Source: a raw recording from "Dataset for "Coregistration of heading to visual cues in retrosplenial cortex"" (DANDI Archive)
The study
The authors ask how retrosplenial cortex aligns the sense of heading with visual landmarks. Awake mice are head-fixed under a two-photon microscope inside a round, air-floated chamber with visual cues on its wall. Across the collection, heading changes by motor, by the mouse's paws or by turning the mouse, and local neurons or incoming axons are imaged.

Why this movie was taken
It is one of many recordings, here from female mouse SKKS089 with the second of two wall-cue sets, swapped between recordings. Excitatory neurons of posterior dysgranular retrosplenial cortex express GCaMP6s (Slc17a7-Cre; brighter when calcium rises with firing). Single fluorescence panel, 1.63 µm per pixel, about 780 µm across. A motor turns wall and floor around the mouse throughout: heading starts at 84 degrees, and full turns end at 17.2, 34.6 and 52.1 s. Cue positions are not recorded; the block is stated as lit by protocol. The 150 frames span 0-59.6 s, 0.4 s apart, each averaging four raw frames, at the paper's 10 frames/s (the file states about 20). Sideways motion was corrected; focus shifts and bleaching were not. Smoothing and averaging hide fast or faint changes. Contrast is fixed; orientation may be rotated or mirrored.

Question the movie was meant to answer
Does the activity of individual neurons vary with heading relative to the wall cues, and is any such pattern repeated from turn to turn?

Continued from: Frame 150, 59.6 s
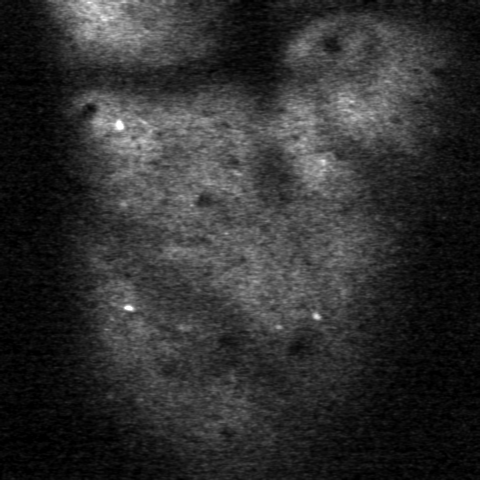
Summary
Retrosplenial excitatory neurons receive visual and head-direction signals, so some could link turning wall cues to an internal heading. GCaMP6s reports their firing indirectly and takes a second or more to clear.

Throughout the movie only a small, shifting subset was bright above dim neuropil. Activity mostly passed from cell to cell in separate bouts: a soma above the lower vessel pair was on from about 5 to 15 s, another toward the central vessel came on near 10 s, and a third stayed active from about 33 to 44 s. A neighbour of the first, about 14 µm away, came on near 21-22 s and stayed lit to the end with brief dips. The soma across the central vessel was bright throughout except for a trough near 20-22 s and a fade after 57 s.

Broader brightenings came on top at 0.4, 24, 34.4, 45.2, 48.8 and 54.8 s, with rises in neuropil that mostly fell back over one or two seconds. The background texture shows a clear disturbance only at 0.0 s and at the jolt of 48.4 s, so shared firing probably explains most of these events, perhaps through arousal or movement; small depth shifts remain possible.

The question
The movie answers this partly. Individual neurons clearly vary in brightness while the heading turns, and opposite changes in neighbours make firing likely. Reliable repetition was not seen. The soma above the lower pair never returned after its first turn; what seemed a return at 21-22 s was its neighbour. The soma toward the central vessel is the best repeat: it came on at 10, 28.0 and 45.2 s, within about 10 degrees of heading, but its bouts lasted from about 2 to 15 s and it also joined events at 34, 42.8 and 49 s. Across about 190 bright spots, patterns agreed between turns no better than when each turn was shifted at random (about 3% passed a 5% test). The same comparison in another mouse, turned with the same kind of cue set, found about 11%, some repeating strongly, so the test can detect repetition. Three and a half turns, long bouts and slow calcium leave weak or broad tuning possible.

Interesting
1. Some neurons stay active far longer than a narrow heading field would allow: one from 33 to 44 s, through more than 200 degrees, and one from 22 s through more than two turns. This could reflect persistent firing, behavioural state or broad tuning. I am fairly sure the bouts are real, unsure of their cause. Many more turns, with pupil and paw tracking and trials in darkness, would separate these.

2. Neurons and neuropil brighten jointly at unrelated headings, once straight after a brain jolt. Elsewhere, fidgets are broadcast across visual cortical areas (PMC9512619), so movement or arousal signals are a likely cause, though behaviour was not recorded here. A calcium-insensitive red marker with video of the mouse would test it.

3. Four somata within about 30 µm above the lower vessel follow different schedules: two were bright at 2 s, a third joined at 5 s, and the fourth came on only after 21 s. Neighbours may receive different inputs, although they may lie at different depths. Their closeness also makes identity easy to confuse. Confidence is moderate. Volumetric imaging and correlation of inferred firing against distance would test it.

